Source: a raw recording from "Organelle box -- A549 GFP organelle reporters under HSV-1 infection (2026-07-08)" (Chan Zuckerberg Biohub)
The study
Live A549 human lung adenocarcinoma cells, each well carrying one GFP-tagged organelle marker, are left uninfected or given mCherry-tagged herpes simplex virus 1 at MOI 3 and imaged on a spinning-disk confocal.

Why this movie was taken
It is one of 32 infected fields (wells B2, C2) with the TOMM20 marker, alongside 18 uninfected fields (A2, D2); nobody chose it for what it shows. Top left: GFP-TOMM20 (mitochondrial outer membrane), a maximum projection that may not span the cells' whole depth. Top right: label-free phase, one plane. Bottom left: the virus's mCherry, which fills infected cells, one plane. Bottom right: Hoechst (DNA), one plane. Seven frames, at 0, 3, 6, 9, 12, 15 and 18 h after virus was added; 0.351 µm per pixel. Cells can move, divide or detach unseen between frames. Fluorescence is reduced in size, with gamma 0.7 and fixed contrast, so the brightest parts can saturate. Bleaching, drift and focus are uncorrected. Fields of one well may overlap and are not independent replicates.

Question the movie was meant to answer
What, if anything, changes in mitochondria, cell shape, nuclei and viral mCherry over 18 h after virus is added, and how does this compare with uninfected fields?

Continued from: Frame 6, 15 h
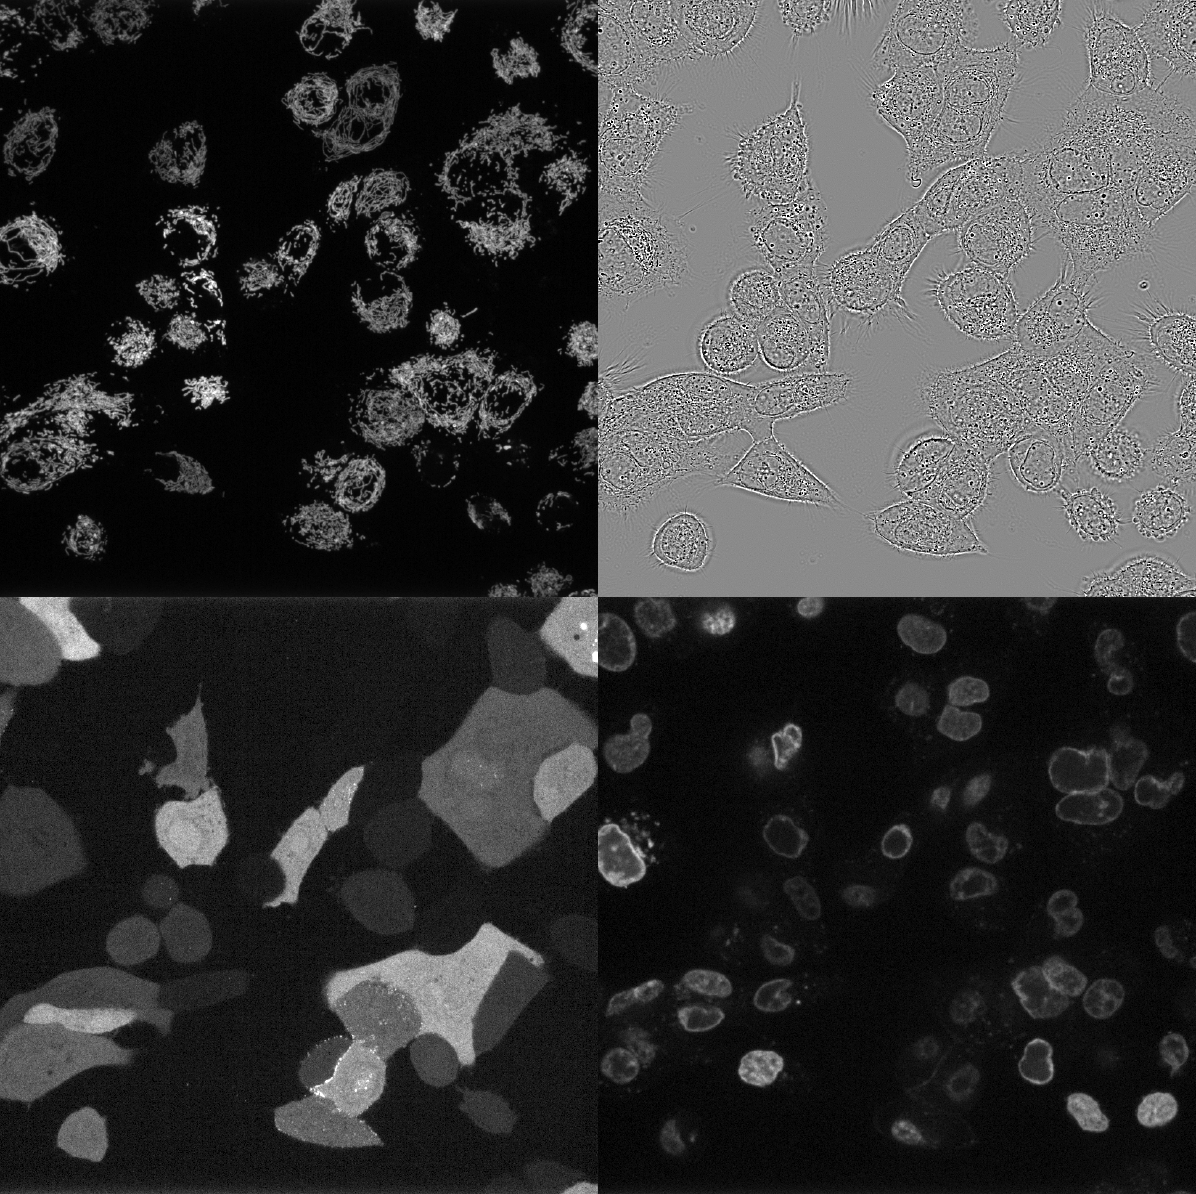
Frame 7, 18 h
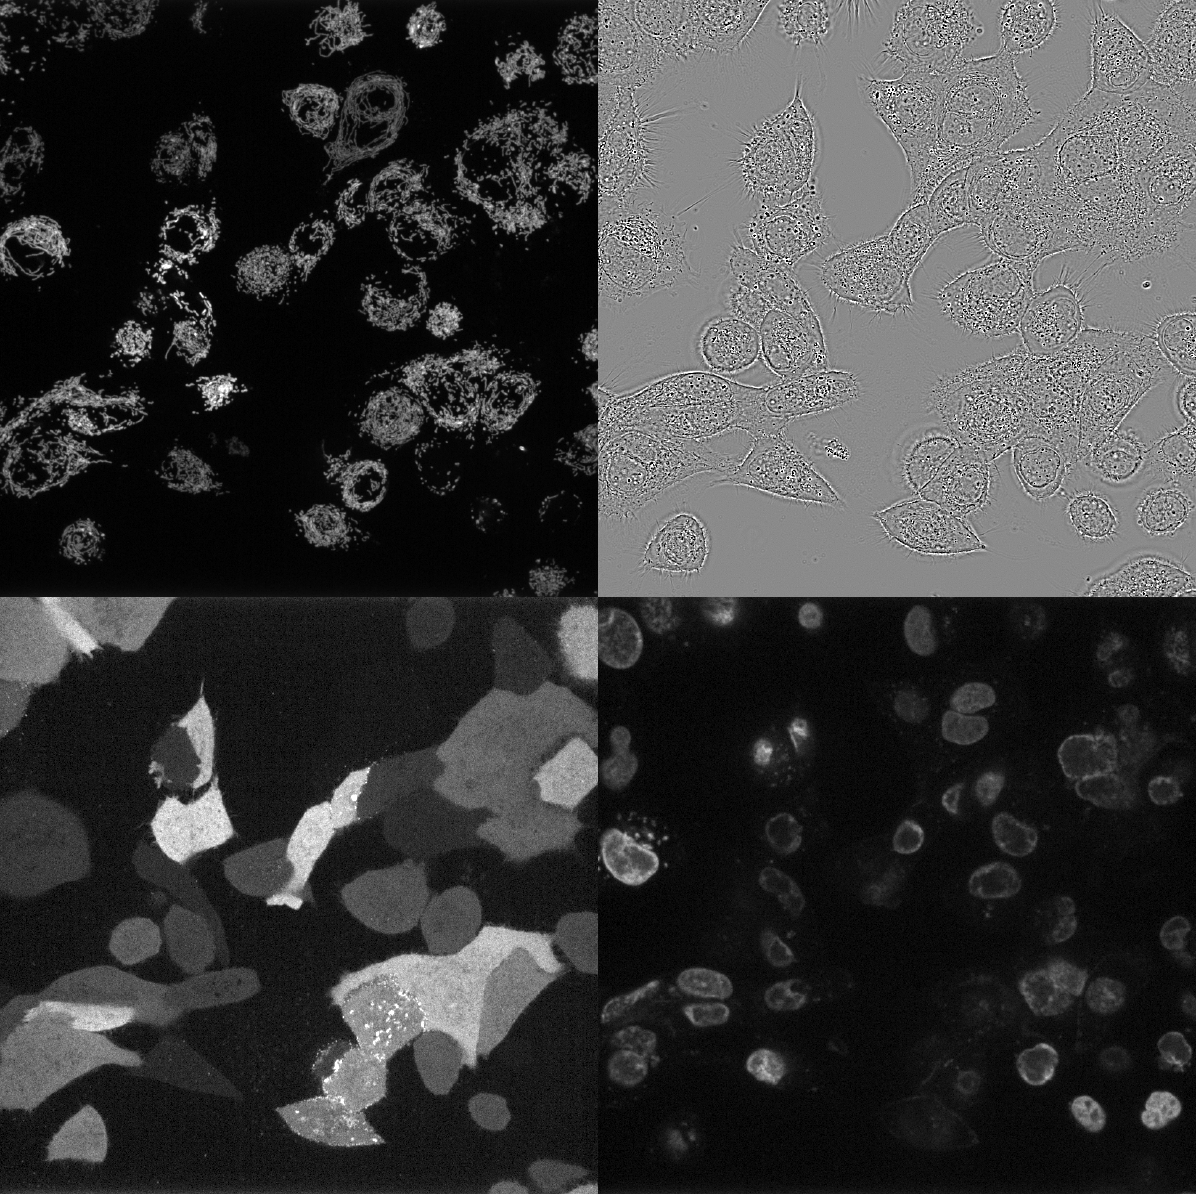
By 18 h viral protein is still building up, and in one cluster it gathers into larger assemblies. mCherry puncta, already along the edges of the cells above and below the punctate cell, have become large and bright inside both. They could be virions passed between neighbours or held at cell surfaces, or endosomal material. The upper cell keeps a dense network of TOMM20 around its nucleus, so this accumulation does not require mitochondrial collapse.

The upper-right syncytium gains support: mCherry is nearly even across the broad body, and short mitochondria form one large ring around clustered nuclei, where two networks had intermingled. Mitochondria across the field stay shorter than at 12 h; two other infected fields shorten likewise, while three uninfected ones change little. The upper pair of nuclei, its mCherry only just above background, still has long filaments, but some bright cells do too, so shortening is an average shift and not a rule for each cell.

The left-centre cell's mCherry now looks even without saturating, so its nuclear enrichment was transient or lies outside this plane. Above it, a dim cell with a condensed nucleus lies within a bright neighbour's crescent, through overlap or partial engulfment. One of three rounded cells has lost its smooth outline beneath a spreading neighbour; its mCherry has shrunk from about 13 to 6 µm across and its TOMM20 has faded, so it is possibly dying. Most cells remain attached, and gaps have stopped widening at about 28%.

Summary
HSV-1 copies its DNA in the nucleus and makes its proteins with the host's machinery, while mitochondria keep fusing and dividing around it. At 0 h these A549 cells had varied mitochondria, some lobed nuclei and no viral mCherry; through 3 h they spread, moved and in one case probably divided. Two cells became faintly positive at 6 h, five were clear at 9 h, about fifteen plain and ten faint at 12 h and about thirty-five at 15 h, with more bright cells by 18 h. This staggered onset probably reflects dose, entry time and cell state, though later spread is possible. From 12 h, and widely by 15 h, Hoechst rimmed darker nuclear interiors, as expected if replication compartments displace chromatin (PMC6832731). Cells retracted from 6–9 h, leaving thin fibres, and gaps grew from 9% of the field at 3 h to about 28% at 15–18 h. Mitochondria became shorter on average by 15–18 h, while some cells kept threads. Most cells stayed attached.

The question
Compared with three uninfected fields, this movie answers it largely. mCherry accumulates (6–18 h) and stays at background in controls. Gaps widen here from 9 h and in two other infected fields, whereas uninfected gaps close to about 1% or less by 18 h, so retraction goes with infection and not with culture or imaging alone, even in cells without detectable mCherry. Chromatin rims appear in roughly a fifth of nuclei at 15–18 h by a strict measure, against at most 4% in controls, and uninfected cells keep entering mitosis while no mitotic figure is seen here. A single plane and Hoechst fading, which controls share to a lesser degree, limit nuclear measurements. Mitochondrial threads shorten by about a third between 12 h and 15–18 h, as in the other infected fields, with little change in controls. This agrees with reported HSV-1 fragmentation (PMC8609356), but it is uneven, and rounding or fading may add to it. Clumps and crescents were there at 0 h and persist in uninfected cells, so they are not viral signs. Six fields, including two from one infected well and two from one uninfected well, do not make a full statistical comparison.

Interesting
1. mCherry puncta lined one rounded cell at 9 h, its border and the cell below at 12 h, and the edge of the cell above by 15 h, and were large inside both neighbours at 18 h. They could be virions moving between cells or endosomal debris. Confidence is high for the puncta, low for transfer. Test with capsid and glycoprotein staining, faster imaging and neutralising antibody, which should leave direct cell-to-cell spread relatively intact.

2. The upper-right broad cell probably fused with its neighbour: shared mCherry, three clustered nuclei and a shared mitochondrial ring at 15–18 h. Confidence is moderate, as overlap is possible. Test by mixing cells with two cytosolic labels, staining membranes, or using a gB-null virus.

3. A cell near the top is probably binucleate: two apposed nuclei share one TOMM20 network from 0 h. Its mitochondria remain long and its chromatin even, and its mCherry is only just above background at 18 h. It may be a very late starter, or may restrict viral expression. Confidence is moderate for binucleation, low for resistance. Test with ICP4 staining, viral DNA FISH and infection rates in many binucleate cells.

